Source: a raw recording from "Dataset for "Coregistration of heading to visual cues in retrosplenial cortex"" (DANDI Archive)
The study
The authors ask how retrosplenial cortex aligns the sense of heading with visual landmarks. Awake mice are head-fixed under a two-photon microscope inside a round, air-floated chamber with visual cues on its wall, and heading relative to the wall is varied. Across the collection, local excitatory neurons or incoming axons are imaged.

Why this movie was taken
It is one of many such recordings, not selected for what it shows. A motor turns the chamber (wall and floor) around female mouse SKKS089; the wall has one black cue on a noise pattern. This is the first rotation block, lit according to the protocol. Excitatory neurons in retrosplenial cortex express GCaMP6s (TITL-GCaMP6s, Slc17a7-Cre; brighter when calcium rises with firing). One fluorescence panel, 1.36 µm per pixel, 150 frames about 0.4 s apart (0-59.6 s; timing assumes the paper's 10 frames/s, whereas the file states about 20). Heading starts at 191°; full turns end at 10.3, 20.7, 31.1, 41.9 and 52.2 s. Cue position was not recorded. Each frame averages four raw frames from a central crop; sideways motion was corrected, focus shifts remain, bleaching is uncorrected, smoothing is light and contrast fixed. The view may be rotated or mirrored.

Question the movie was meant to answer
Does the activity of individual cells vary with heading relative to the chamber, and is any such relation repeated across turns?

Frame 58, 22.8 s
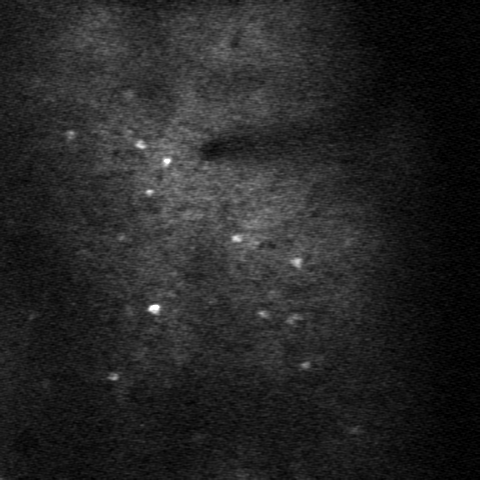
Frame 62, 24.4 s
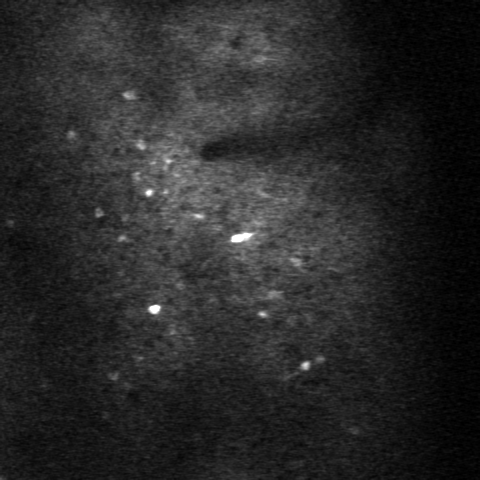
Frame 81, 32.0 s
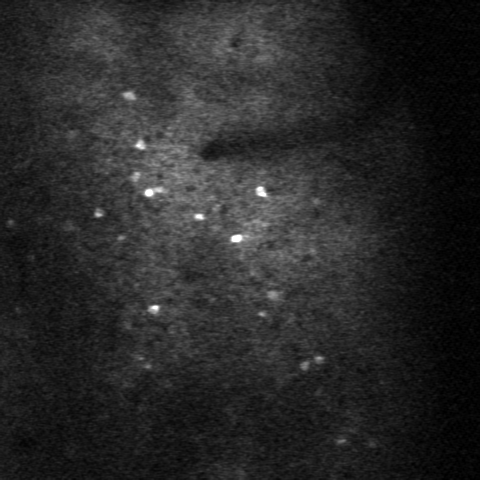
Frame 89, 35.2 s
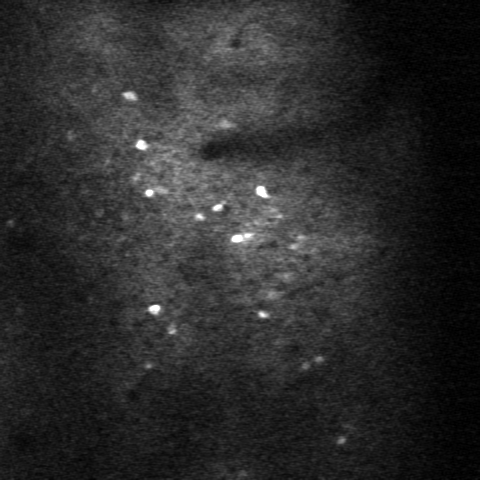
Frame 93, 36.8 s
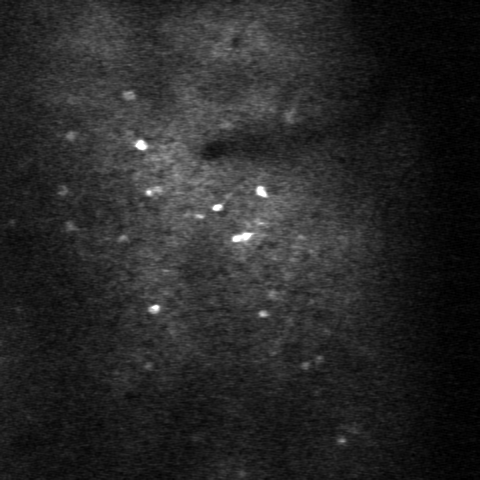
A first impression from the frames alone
Lull-then-rebound cycle of about 10 s that could be turn-locked drive or an intrinsic infraslow rhythm. Seen: quieter moments near 23, 34, 44 and 54 s are each followed within about 1-2 s by several separated cells brightening (about 24, 35, 45 and 55 s). The clearest is 44.4 to 44.8 s, when the upper-left cell, the small cell beside the central group and the two-lobed body jump in one frame. By the notes' counts, 32 of 48 onsets in turns three to six fall at 90-150° of the turn. Established: cortex, arousal systems and vasomotion can fluctuate on scales near 10 s without a stimulus. Inference: the turn period (10.3-10.8 s) lies so close to this that heading and an internal rhythm are nearly indistinguishable here. A shared oscillation would explain why the phase repeats while the members change.

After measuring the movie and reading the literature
Cell activity dips once per chamber turn
In this one-minute recording the average activity of 82 detected retrosplenial cell spots is lower at one range of chamber angles than just after it on all six turns, a dip that two other recordings of the same mouse partly share and three other mice do not; its cause, and whether it follows angle or time, remain untested.

Whether this dip follows chamber angle or elapsed time cannot be decided within this clip: turns last 10.3-10.8 s, and a 10.25 s period fits as well as heading (R2 0.39 and 0.33). Dark, stopped or irregular rotation, stepping and pupil were unavailable.

What is seen: the mean of 82 detected ROIs is lower at 260-310° than at 320-50° on 6 of 6 turns. Troughs near 13, 23, 34, 44 and 54 s fall at 279-295°, with two further troughs elsewhere. The reader's four lulls are right, one was missed. The rebound is modest: 16-22 ROIs rise, against 13.6 at any time. At 44.8 s four ROIs jump and none falls. I count 27 of 65 onsets at 90-150° of turns 3-6, not 32 of 48, with p=0.07 for a free window and none of this excess in turns 1-2.

The claimed 10 s cycle is fragile: its autocorrelation falls from 0.28 to -0.04 as ROI selection becomes stricter, while the angular dip persists in 6 of 6 turns.

With the window fixed from this clip, the same mouse shows the dip in 3 of 3 turns at 18.5 s per turn and 3 of 4 at about 15 s per turn; three other mice show 7 of 15. This favours angle over clock in one mouse. Against it, only one of those movies survives correction, the whole-profile match is not significant across five movies (p=0.11), and the second same-mouse movie has no turn-to-turn agreement. No other movie has a significant 8-12 s cycle.

Cause is untested. The chamber slows near 280° and 0°; removing speed halves the dip, though speed itself is not significant (p=0.25). Some ROIs are heading-reliable (15 of 82), but the per-cell lull effect does not repeat between halves (r=0.07). Part of the change is field-wide, 8.5-10%, and two lulls follow hatch or texture loss; gain division and interpolation do not remove the dip. Averaging cannot create it, but an excerpt of five full turns could flatter a chance pattern.

The source paper reports heading cells over-represented near 0°, the nearest known result; infraslow arousal-linked activity (PMC6458908) is the main rival. I put turn-locked drive at about 50% for this mouse (inference), and an entrained internal rhythm at 6%.

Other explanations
1. Internal about 10 s fluctuation (arousal, infraslow, vasomotor) that matches the turn: about 18%. For: 10.25 s fits as well as heading; 5-10% field-wide change; population rate tracks pupil at <=0.1 Hz in other work (PMC6458908). Against: 0 of 5 other movies show a significant 8-12 s cycle (weak sub-threshold peaks at 8.75 s in rec_16005643, 8.5 s in rec_16005709); the cycle vanishes with stricter ROIs.

2. Uneven rotation speed or a resulting change in stepping, a turn-locked cause: about 12%, counted apart from the 50%. For: chamber slows near 280° and 0°; r=-0.45 with speed 1.6 s earlier; regressing speed halves the dip (0.26 to 0.13, 5 of 6 turns) and cuts the 10.4 s autocorrelation to 0.14. Against: speed R2 0.25 has roll p=0.25; rec_16005643 turns evenly but has the dip; rec_16005630 has stronger stalls and speed correlation only -0.14 to 0.

3. Chance clustering with a window chosen after looking: about 15%. For: free-window p=0.07, turns 1-2 onsets at chance, whole-clip Rayleigh p=0.51, family-wise p=0.11. Against: turn-to-turn p=0.005; 3 of 3 turns in a second movie.

4. Focus, hatch, or brightness artefact: about 5%. For: two lulls follow texture loss; field gain moves 10%. Against: survives gain division and interpolation; cells more than double in one frame.

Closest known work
Nearest: PMC10082791 (source; opened). Same preparation; heading tuning with uneven coverage of angles. Left as new: a whole-population dip seen turn by turn in one mouse, cause unknown.

PMC6458908 (opened): infraslow population rate tracks arousal in mouse cortex; no rotation, electrophysiology.

PMC10781645 (opened): minute-scale sequences in entorhinal cortex, not in parasubiculum or visual cortex; slower than this.

PMC11023696 (opened): spontaneous vasomotion about 0.1 Hz and its entrainment by a 0.25 Hz visual stimulus; vessels, not neurons.

PMC8823706 (opened): retrosplenial angular velocity coding requires vestibular input; the head is still here.

PMC7064342 (abstract only): retrosplenial landmark anchoring in head-fixed mice.

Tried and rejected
First low-threshold ROI pass gave 1804 mostly noise peaks tied to hatch; replaced. Whole-clip Rayleigh locking: null (p=0.51). Population cycle at turn lag in other movies: below the maximum null in rec_16005667 (0.17 v 0.33) and rec_16005643 (0.24 v 0.36), so my earlier use of these as support is withdrawn. Heading AR1 tests in other movies: p=0.03, 0.28, 0.07, 0.93, 0.89, uncorrected. Between-turn reliability in others: p=0.18, 0.14, 0.08, 0.93, 0.94. Profile match in others: r=0.08, -0.03, 0.69, -0.17, 0.27, family-wise p=0.11. Per-cell consistency between halves: r=0.07. Data handling: averaging four frames sets 0.4 s resolution and makes rises look like one-frame jumps; it cannot make a 10 s dip. Rigid registration leaves focus shifts. The 59.6 s excerpt contains only 5 full turns, which could make a chance cycle look regular. If the stated 20 frames/s were right, all periods halve, but the turn would then be about 11.6 rpm, outside the paper's 3-7 rpm.

